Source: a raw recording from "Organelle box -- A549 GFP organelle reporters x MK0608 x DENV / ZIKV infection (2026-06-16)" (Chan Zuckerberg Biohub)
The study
Live human A549 lung adenocarcinoma cells, each well carrying one GFP organelle marker and one mCherry virus reporter, are filmed with or without dengue or Zika virus, and with MK-0608 (an inhibitor of viral genome replication) or DMSO.

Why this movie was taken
It is one of 8 fields from well B5, an uninfected control given 30 uM MK-0608, for comparison with uninfected DMSO and Zika-infected wells. Nobody chose it for what it shows. Top left: GFP-TOMM20 (mitochondrial outer membrane), a maximum projection that may miss part of the cells' depth. Top right: label-free phase, one plane. Bottom left: mCherry pAL17, a Zika translocation sensor; from general knowledge, such sensors are anchored in the endoplasmic reticulum and move to the nucleus when cut by viral protease. Bottom right: merge, GFP green, mCherry magenta. Spinning-disk confocal, 0.353 µm per pixel. Only 4 frames, at 0, 6, 12 and 18 h after the first; cells can move, divide or detach unseen between them. Display is gamma 0.7 with fixed contrast; bright parts may saturate. Bleaching, drift and focus are uncorrected. Fields may overlap.

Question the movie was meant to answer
Without virus but with MK-0608, do mitochondria, sensor location, or cell number and shape change over 18 h, and if so how?

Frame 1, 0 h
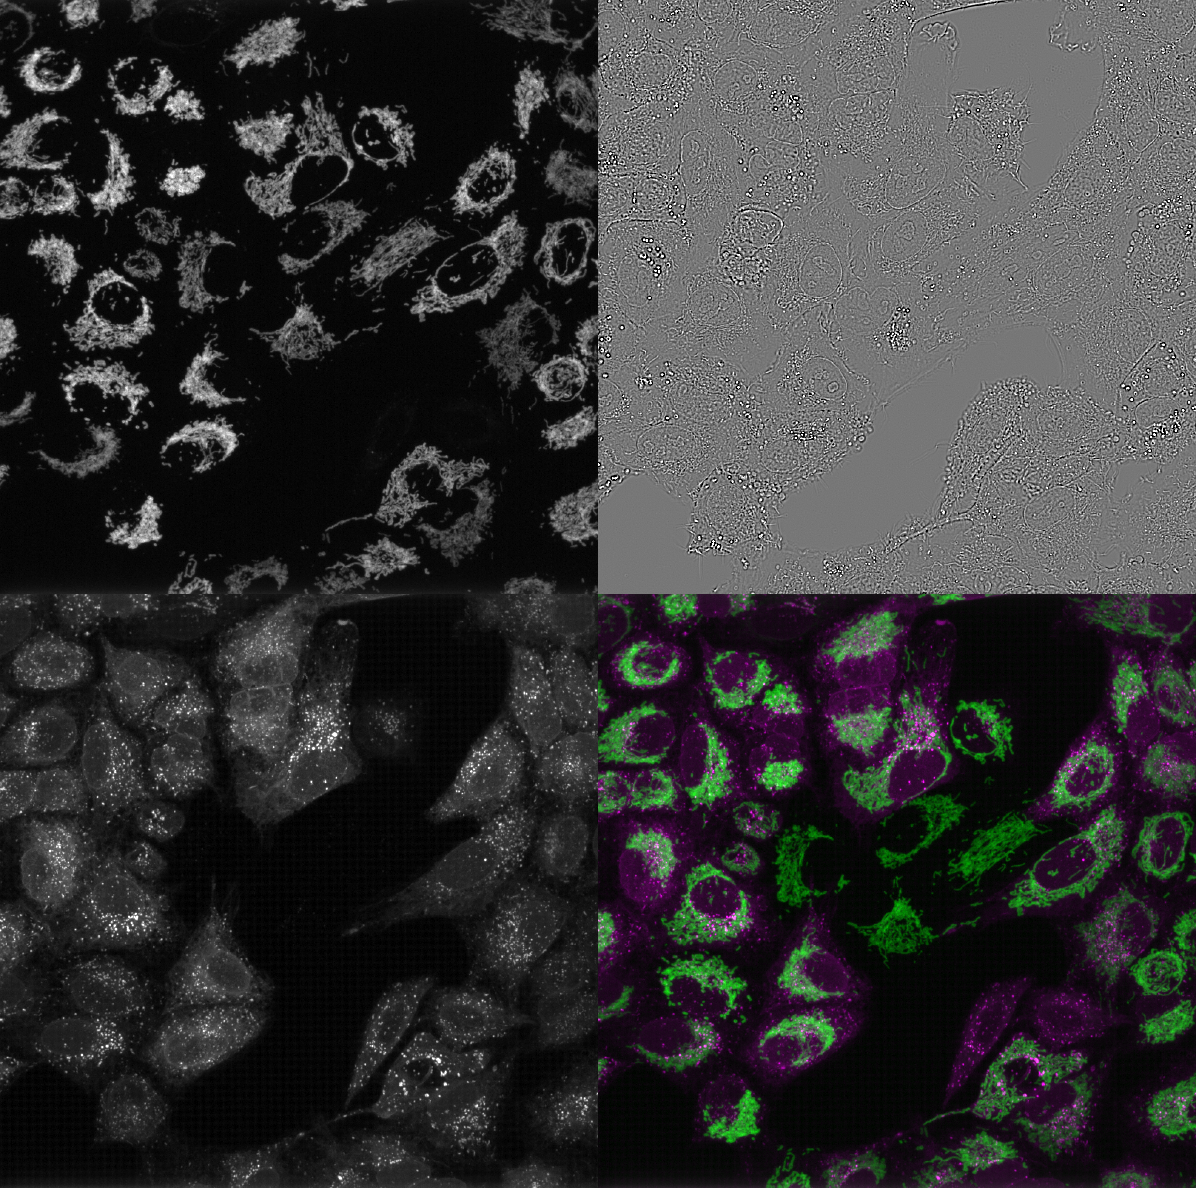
These A549 cells are uninfected, so the movie tests whether MK-0608 alone disturbs them. The drug is a nucleoside analogue that, once phosphorylated, stops the flavivirus polymerase from extending RNA. Some related 2'-C-methyl nucleosides are also used by the mitochondrial RNA polymerase, which makes mitochondria a sensible place to look for toxicity. TOMM20 marks their outer membrane, whose shape reflects the balance of fusion and fission. The sensor should stay on the ER unless viral protease frees its reporter to enter the nucleus; with no protease here, nuclear gain would be a false signal.

At this point most cells look healthy and spread, in a patchy sheet with open gaps. Their mitochondria form threads and dense networks beside or around the nucleus, some reaching into thin extensions, while a few cells hold shorter pieces. The sensor fills the cytoplasm without strong nuclear accumulation; its bright puncta are probably lysosomes or aggregates, since mCherry survives acid. Expression is mosaic: several central cells carry TOMM20 with almost no sensor, and a few near the lower gap show the reverse. Two small, compact neighbours carrying both markers could be new daughters or stressed cells; one frame cannot decide.

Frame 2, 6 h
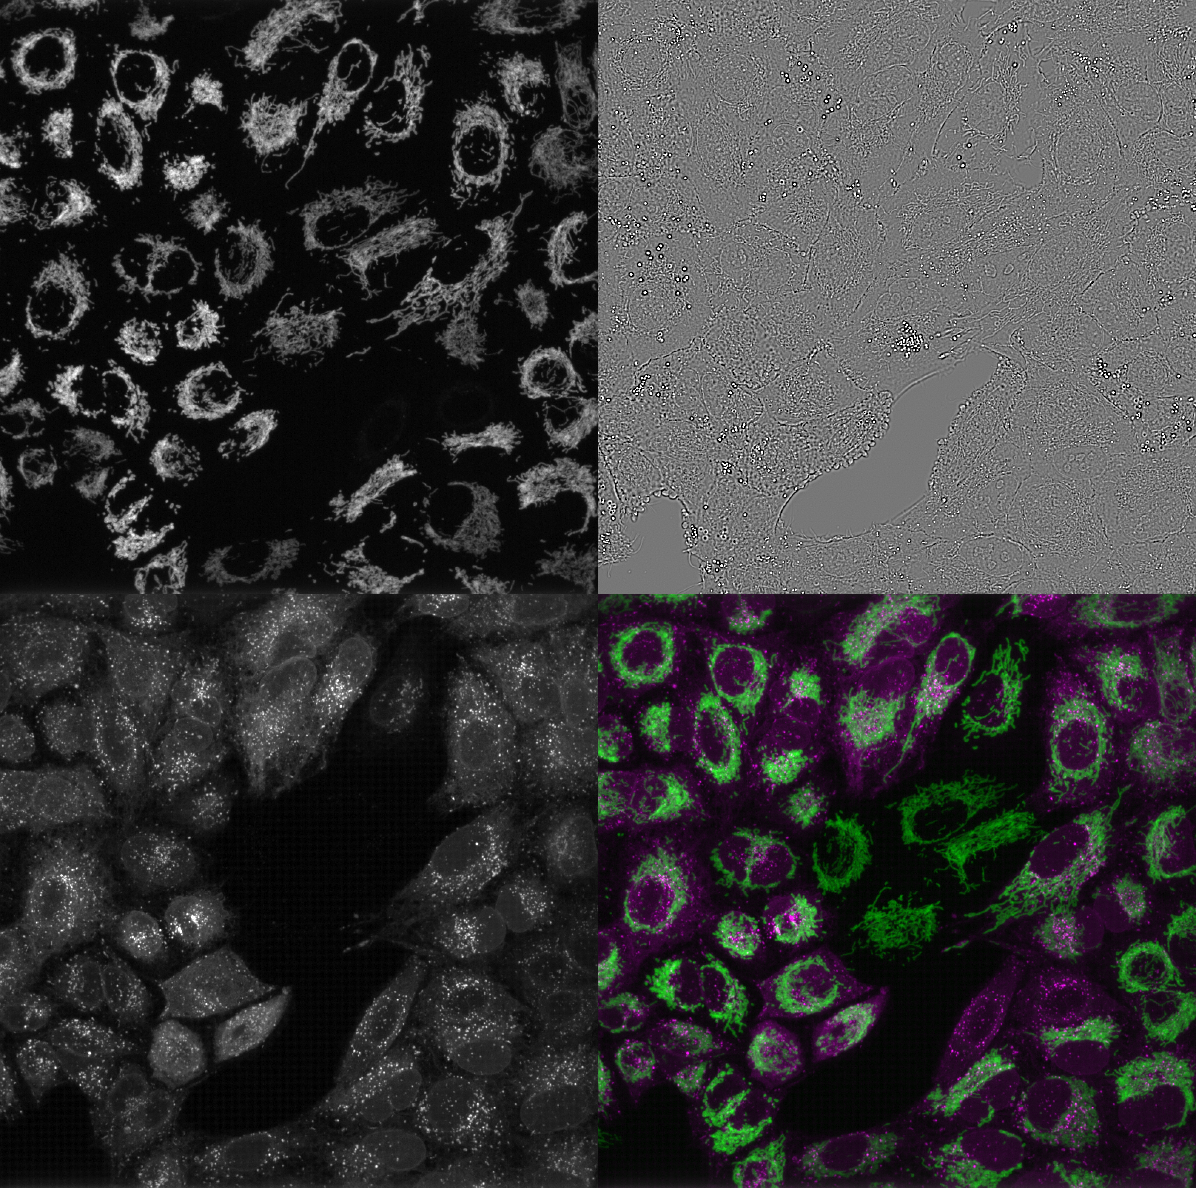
The cells keep spreading and probably dividing under MK-0608, so the drug has not visibly stopped growth by 6 h. Phase shows the upper gap mostly filled and the lower one narrowed as cells move into free space. Beside the lower gap, smaller cells, some in neighbouring pairs, now sit where fewer large ones lay. Mitosis between frames best explains this, though migration could contribute. Near the earlier compact pair, mitochondria now surround two adjoining nuclei, which may be those daughters re-spreading, or one binucleate cell; their identity is uncertain.

Mitochondria remain threads and perinuclear networks. A flattened cell right of centre extends long, branching tubules, probably along microtubules as it spreads, and no general fragmentation appears. This argues against early gross toxicity, but TOMM20 shape cannot exclude reduced mitochondrial transcription. The sensor stays mainly cytoplasmic and punctate. Some nuclei look about as bright as their cytoplasm, but none clearly gains reporter, and the brighter compact cells may simply be thicker.

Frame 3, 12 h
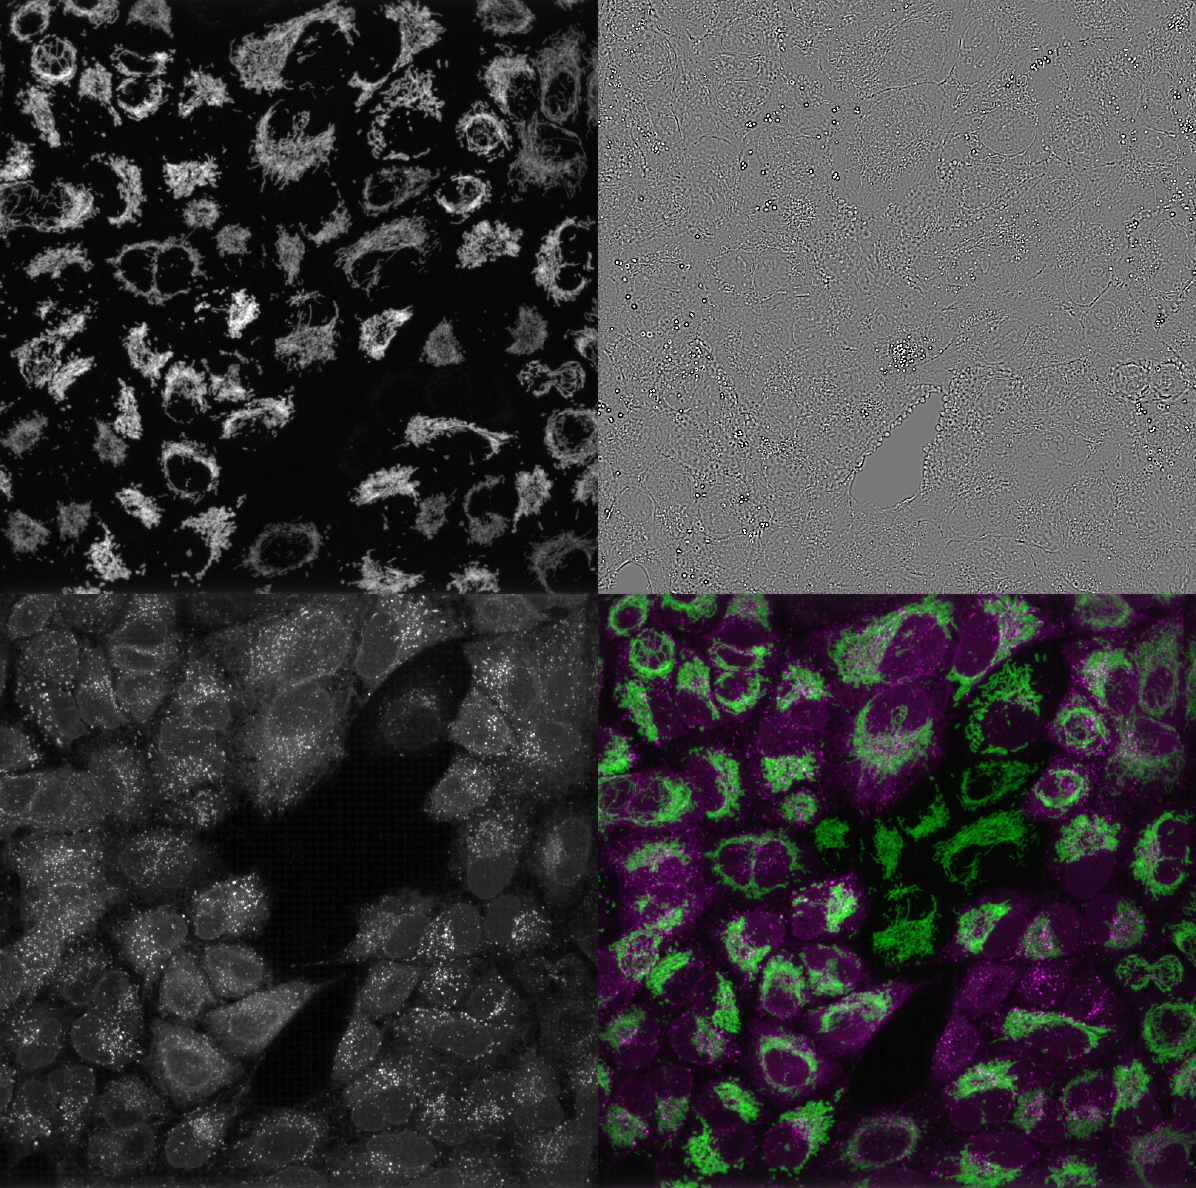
The A549 cells are still dividing under MK-0608 and have packed into a nearly closed sheet, with only about 1% of the field still bare. At the right edge two rounded cells touch, their mitochondria drawn into a figure-eight, which fits a division just ending. Cells with little or no sensor in the centre serve as a natural lineage mark: about five have become about seven, better explained by division than by migration. The cell outlining two nuclei keeps that form after 6 h, making a binucleate cell more likely than separating daughters.

Mitochondria now sit in more numerous, closely spaced masses, many on one side of the nucleus, because more cells share the same space. Some cells hold short rods and dots and some central cells keep long threads, but this mixture was there before. Across the field the average mitochondrial segment stays near 6 µm and isolated small pieces take no larger share, so crowding has rearranged the organelles without tipping the balance measurably toward fission. Overlap inside dense masses could still hide a small change. The sensor remains cytoplasmic and punctate, without clear nuclear gain.

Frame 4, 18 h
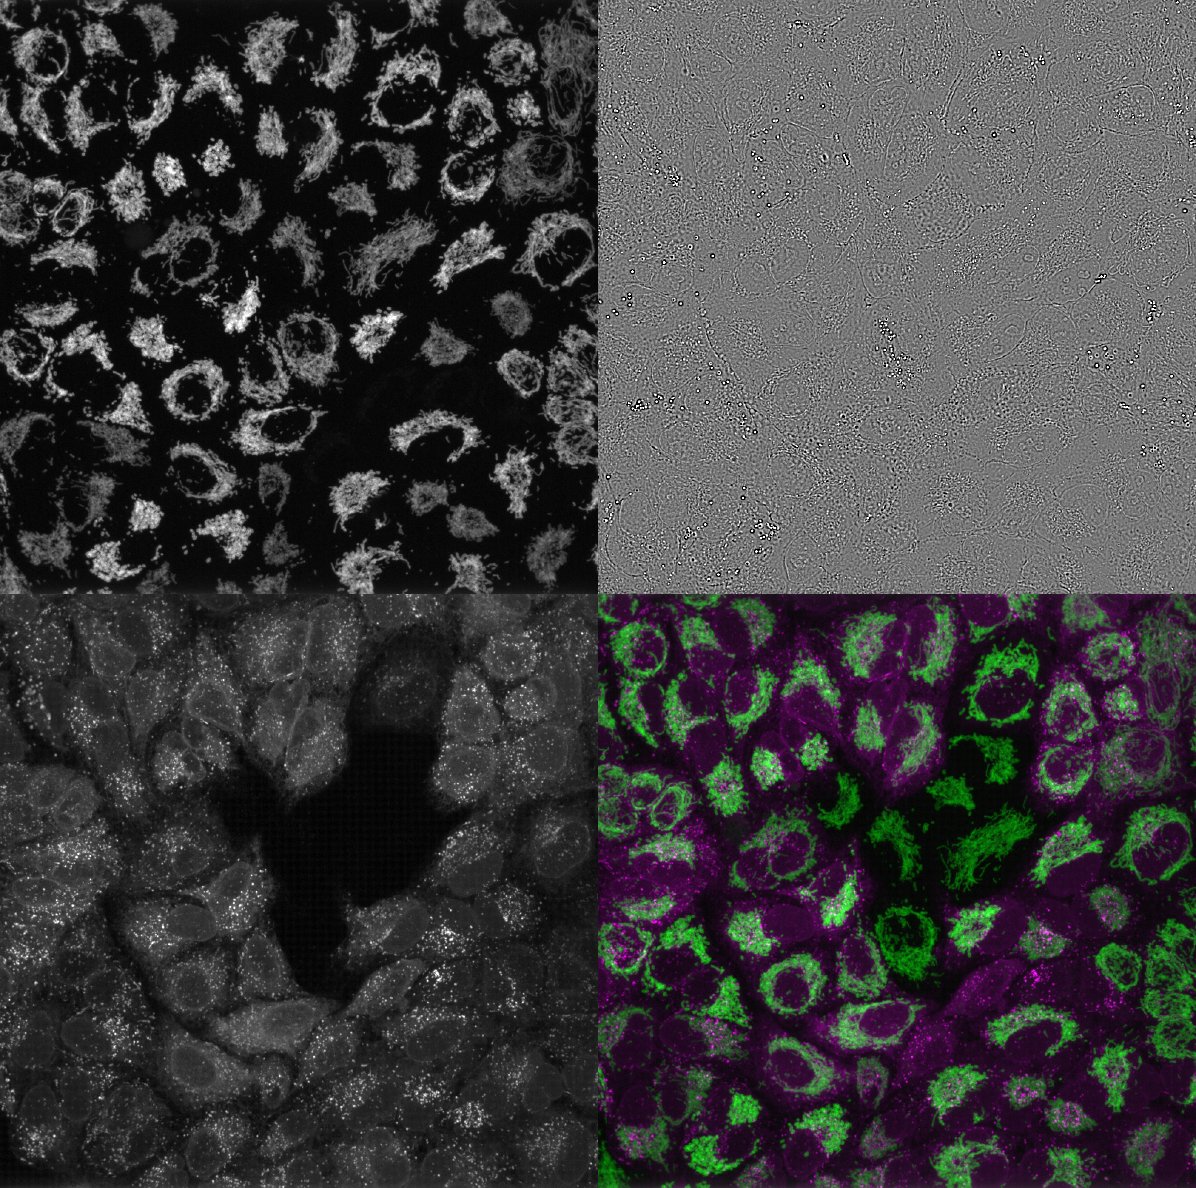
The A549 cells have closed the last gaps and are still dividing after 18 h of imaging under MK-0608. Phase now shows a continuous sheet where the lower opening was, and sensor-expressing cells from both sides have elongated and met there, so motility and adhesion persist. Just above the near sensor-free patch, two large, bright sensor cells have been replaced by four smaller ones, in two pairs that each share a straight, sensor-rich border, as sister cells would. The rounded pair at the right edge is gone and flattened cells lie there, as expected if those daughters re-spread. The sensor-free patch still holds about seven cells, so division in this interval is uneven rather than stopped. The supposed binucleate cell still has two nuclear outlines, now partly overlapping, with mitochondria wrapping one more fully than the other; two nuclei held together for 12 h strengthen that reading.

Mitochondria remain a mixture of threads, rings and dense clusters, with no general fragmentation. One sensor-free cell has exchanged its threaded cap for a wreath around the nucleus, while a neighbour keeps long threads. Continuing transport and network remodelling probably explain this better than collapse. The sensor stays cytoplasmic and punctate, its level in nuclei close to that in the surrounding cytoplasm, as expected without viral protease.

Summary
These uninfected A549 cells kept spreading, migrating and dividing under MK-0608. At 0 h they formed a patchy sheet with about 13% of the field bare; this fell to about 5% at 6 h, 1% at 12 h and none at 18 h. By 6 h, smaller paired cells near the lower gap suggested mitosis between frames. At 12 h a touching, rounded pair with figure-eight mitochondria fitted late division, and the sensor-free group had grown from about five cells to seven. By 18 h two large sensor cells had been replaced by two pairs of smaller ones. Migration narrows gaps, and division adds cells that crowd together with smaller footprints.

TOMM20 showed threads, rings and perinuclear networks throughout, with individual cells rearranging theirs. Dense one-sided clusters became more numerous with the cells, but mitochondrial segments did not shorten appreciably. The sensor stayed mainly cytoplasmic, with bright puncta probably marking lysosomes or aggregates; mCherry can be released from fusion proteins and persist in lysosomes [PMC3931630]. Without viral protease, nothing should release its reporter, and no cell gained a clear nuclear signal.

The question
Cell number rises: mitochondrial masses go from roughly 50 at 0 h to roughly 75 at 18 h, an approximate count that includes cells crossing the edges. Cells become more compact as the sheet closes, their average footprint falling by about a fifth, without widespread rounding or loss. Mitochondria redistribute within smaller cells but do not measurably fragment: average segment length is 6.2, 6.4, 6.1 and 5.9 µm in the four frames, whereas in one Zika-infected DMSO field the same measure falls from 6.4 to 5.2 µm. Sensor location does not visibly change: in sampled nuclei its level is typically about equal to the nearby cytoplasm, against about four times higher in that infected field at 18 h. One uninfected DMSO field also gains cells by about half, closes most of its gaps, keeps similar mitochondria and shows no general nuclear gain. Thus MK-0608 causes no gross toxicity here and no change clearly distinct from that control, but one control field, and TOMM20 shape alone, cannot exclude slightly slower growth or reduced mitochondrial transcription or respiration.

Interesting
First, the area covered by mitochondria rises from about 27% to 39% of the field, roughly in step with cell number, so outer-membrane content appears to keep pace with division. Projected area is only a rough proxy for mass. A 2'-C-methyl adenosine triphosphate related to this drug can stop the mitochondrial RNA polymerase in vitro [PMC3499576], and such an effect might leave the outer membrane looking normal. Measuring mitochondrial RNA and respiration in DMSO and MK-0608 cells would tell.

Second, one sensor-free central cell appears to keep a cluster of refractile granules at all four times, while its mitochondria change from a threaded cap to a wreath by 18 h. The granules could be lipid droplets or lysosomes; I am fairly confident they persist, but not of their identity. BODIPY and LysoTracker, with faster imaging, would tell.

Third, many nuclei look about as bright as their cytoplasm in the sensor channel despite no virus, and the uninfected DMSO field shows the same, so this is a baseline rather than a drug effect. It could be a small pool of free reporter in the nucleus or signal from ER above and below it; this movie cannot separate them. Optical sections and a protease-resistant sensor would decide, and would set the false-positive threshold for Zika wells.

